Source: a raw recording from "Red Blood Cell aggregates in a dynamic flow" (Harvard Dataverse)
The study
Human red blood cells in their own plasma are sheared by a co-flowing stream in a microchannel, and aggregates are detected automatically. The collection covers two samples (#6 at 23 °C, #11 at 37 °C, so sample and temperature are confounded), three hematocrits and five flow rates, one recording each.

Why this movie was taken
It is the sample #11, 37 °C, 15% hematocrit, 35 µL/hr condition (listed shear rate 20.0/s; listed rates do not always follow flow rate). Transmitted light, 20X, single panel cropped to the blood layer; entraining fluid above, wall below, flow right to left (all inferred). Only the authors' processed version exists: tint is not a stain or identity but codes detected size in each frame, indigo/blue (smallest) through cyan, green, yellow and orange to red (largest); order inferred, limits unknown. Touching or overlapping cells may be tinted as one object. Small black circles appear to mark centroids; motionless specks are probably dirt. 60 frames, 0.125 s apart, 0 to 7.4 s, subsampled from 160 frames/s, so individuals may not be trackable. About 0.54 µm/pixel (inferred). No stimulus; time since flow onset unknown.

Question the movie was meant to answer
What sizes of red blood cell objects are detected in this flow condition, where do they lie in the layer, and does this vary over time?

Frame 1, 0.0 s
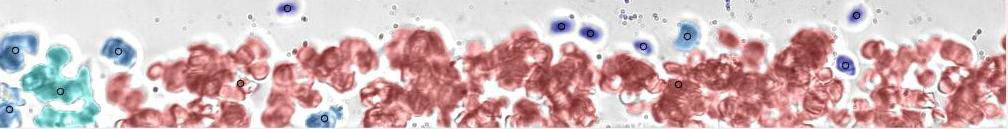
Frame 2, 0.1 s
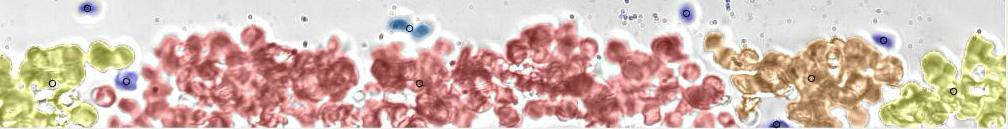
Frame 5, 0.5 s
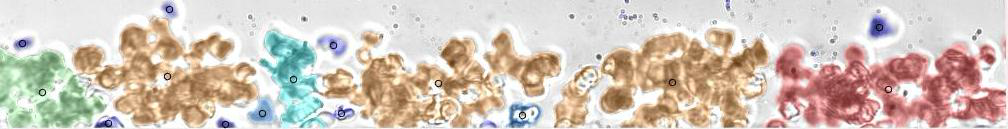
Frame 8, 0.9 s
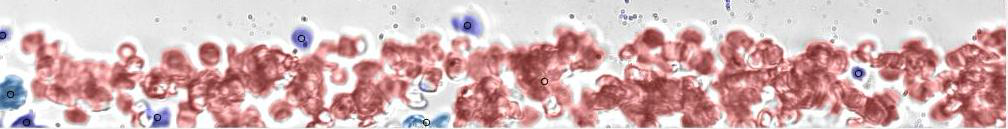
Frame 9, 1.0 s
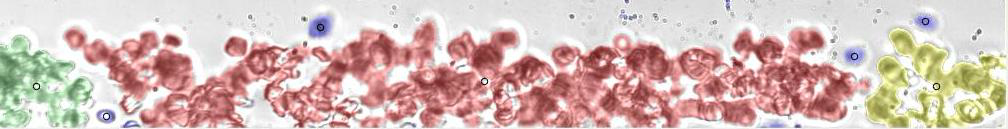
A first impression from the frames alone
Gaps and clusters do not look as slanted as the measured shear should make them. At the notes' 15–18/s, one 0.125 s frame gives about 2 units of strain, so a straight gap 30 µm deep should lean by roughly 60 µm, with the fluid side leading. Many full-depth gaps instead look upright. At 1.3 s the upstream cluster even seems to lead on its lower, wall-facing side, opposite to simple shear. Lobes also keep their order and spacing (4.0–4.1 s). Inference: clusters may move as stiff or rotating blocks with shear confined to thin bridges or to the wall, or each gap may be freshly opened. Either would mean that mean shear rate poorly describes the load on individual links.

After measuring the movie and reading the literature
Upright gaps in sheared blood need no stiff blocks
Plasma gaps between red-cell clusters show no average lean although the layer shears by about two units per frame, but a layer of freely moving discs would look much the same, and the movie cannot tell whether single gaps tilt, close or travel with stiff clusters.

Two things cannot be tested here: following single gaps (frames are about two strain units apart) and comparing with non-aggregating cells. The test I could run, the fate of upright gaps, did not succeed gap by gap: in 40 of 79 gaps the path predicted by mean shear was emptier than an upright path. The cause of the upright look is therefore unresolved.

The observation holds. Over the cell depth, consecutive frames are best joined by 2.25 units of shear (CI 1.75-2.5), or 18/s, better than a rigid shift in 43 of 59 pairs. Yet clear paths through about 31 µm are mostly vertical and lean equally both ways (asymmetry 0.002, CI -0.18 to 0.17). Shear added artificially to the frames is recovered, so a general lean of 0.5 would have been seen. Of six named frames, two are upright, and the backward lean at 1.3 s is real. All four other movies opened also lack net lean.

The inference is not needed. Lean in a single frame reflects how gaps are born and how long they last, not the time between frames. Random discs carried by the full shear also show upright, near-symmetric gaps. They do not explain why upright gaps are more common in the movie (0.96% against 0.21%); clustering probably does (inference).

Averages lean towards ordinary tilting: one frame after being upright, gaps are emptiest along forward-tilted paths (0.670, against 0.697 upright and 0.722 backward). In two of three slow movies forward beats backward (37 of 55; 144 of 222), but in none does forward significantly beat upright.

Several results favour the reader. In both slow 15% movies the upper layer moves nearly as a plug, with shear nearer the wall, and fitted rates lie below the listed ones. In the main movie, 17 µm patches match at least as well undeformed as sheared, whereas sheared simulated clusters show the opposite. At 26 µm the two tie. Full 64° rotation fits worse than no deformation.

Could processing produce this? Only the tinted, half-size, 8 frames/s excerpt exists. Overlap of cells at several depths in transmitted light can hide leaning gaps and weaken correlations; wide tinted masks favour short, vertical clear paths; row averages cannot exclude rare blocks; gap pieces are not all independent. Object colour was not used.

The nearest paper opened, PMC6053157, reports mean velocity profiles and that aggregates form and break. Gap orientation appears new but modest. Whether mean shear describes the load on individual links stays open.

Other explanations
1. Stiff blocks with shear confined near the wall or to bridges (about 20% as the main cause here). For: in the slow 15H movies the upper cell layer is plug-like. 15H_Q5: -0.8/s in rows 10-70, 2.4/s in rows 72-130. 15H_Q7.5: 0.0/s in rows 70-110, 3.2/s in rows 110-152. 10H_Q5: only 0.4 and 0.8/s. All are below the listed 6.5, 9.0 and 5.41/s. In the main movie, patches 17 µm wide match at least as well undeformed (excess 0.068) as sheared (0.054; difference CI -0.001 to 0.030); a persistent-cluster simulation with full shear gave the opposite order, 0.074 against 0.122. Against: full-depth shear in 43 of 59 pairs; at 26 µm undeformed and sheared tie (0.063, 0.064), and the correct shear beats the reversed one (CI 0.019-0.047).

2. Rotating clusters (about 15%). For: 15 µm patches in 15H_Q5 match slightly better rotated (0.4934) than sheared (0.4875). Against: tie at 26 µm; 15H_Q7.5 inconclusive; in the main movie the expected 64° rotation does worse than no deformation (0.032 against 0.068, CI of difference 0.020-0.052; 26 µm CI 0.011-0.045), although 32° gives 0.064.

3. Every upright gap freshly opened (overlaps the best explanation; not testable at 8 frames/s).

4. Overlay or projection artefact for the absence of lean (about 10%): see full report.

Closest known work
PMC6053157 (opened, in parts) is nearest: same group and kind of experiment, including sample #11; mean velocity profiles, and aggregates forming and breaking. Left as new: a count of gap orientation, with no net lean in 5 of 5 movies, and plug-like cell motion in the upper layer of two slow 15% movies, which departs from the linear profiles described for 10% but is a side result, unverified.
PMC7231323 (opened, in parts): simulated rigid fractal aggregates tumble in simple shear; dilute, no red cells.
PMC8113559 (opened; no match for rotation, orientation, anisotropy).
PMC5554189 and PMC5355999 (abstracts only): rouleau shape at equilibrium; aggregate sizes at a bifurcation.

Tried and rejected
First shear map returned no output; replaced.
Texture correlation peaks at the same shear but only at 0.034.
The first report's claim that tracked gaps tilt forward is withdrawn as a statement about single gaps: 40 of 79. Its claim that no plug exists is narrowed to the main movie: slow-movie rows had been chosen in the sheared lower part, and the upper parts are plug-like in two.
Best-lean intervals after one frame in slow movies are 0.2-0.5, 0.0-0.4 and 0.1-0.2. At two frames, 15H_Q5 (both directions) and 10H_Q5 do not exclude zero; beyond that intervals are wide and some estimates have the wrong sign (15H_Q5 at -4; 10H_Q5 at +4 and +6).
Row-block shuffle null: upright lines 0.02% against 0.58% real. The disc model gives 0.21% where the movie gives 0.96%, so discs explain the symmetry, not the abundance.
The clustered model, with affinely carried clusters, leans forward after one frame, unlike the movie; it was also denser (0.83-0.85 against 0.80).
10H_Q35 gap tracking not run; its layer shear fits 22/s (36 of 59 pairs), against a listed 78.6/s.

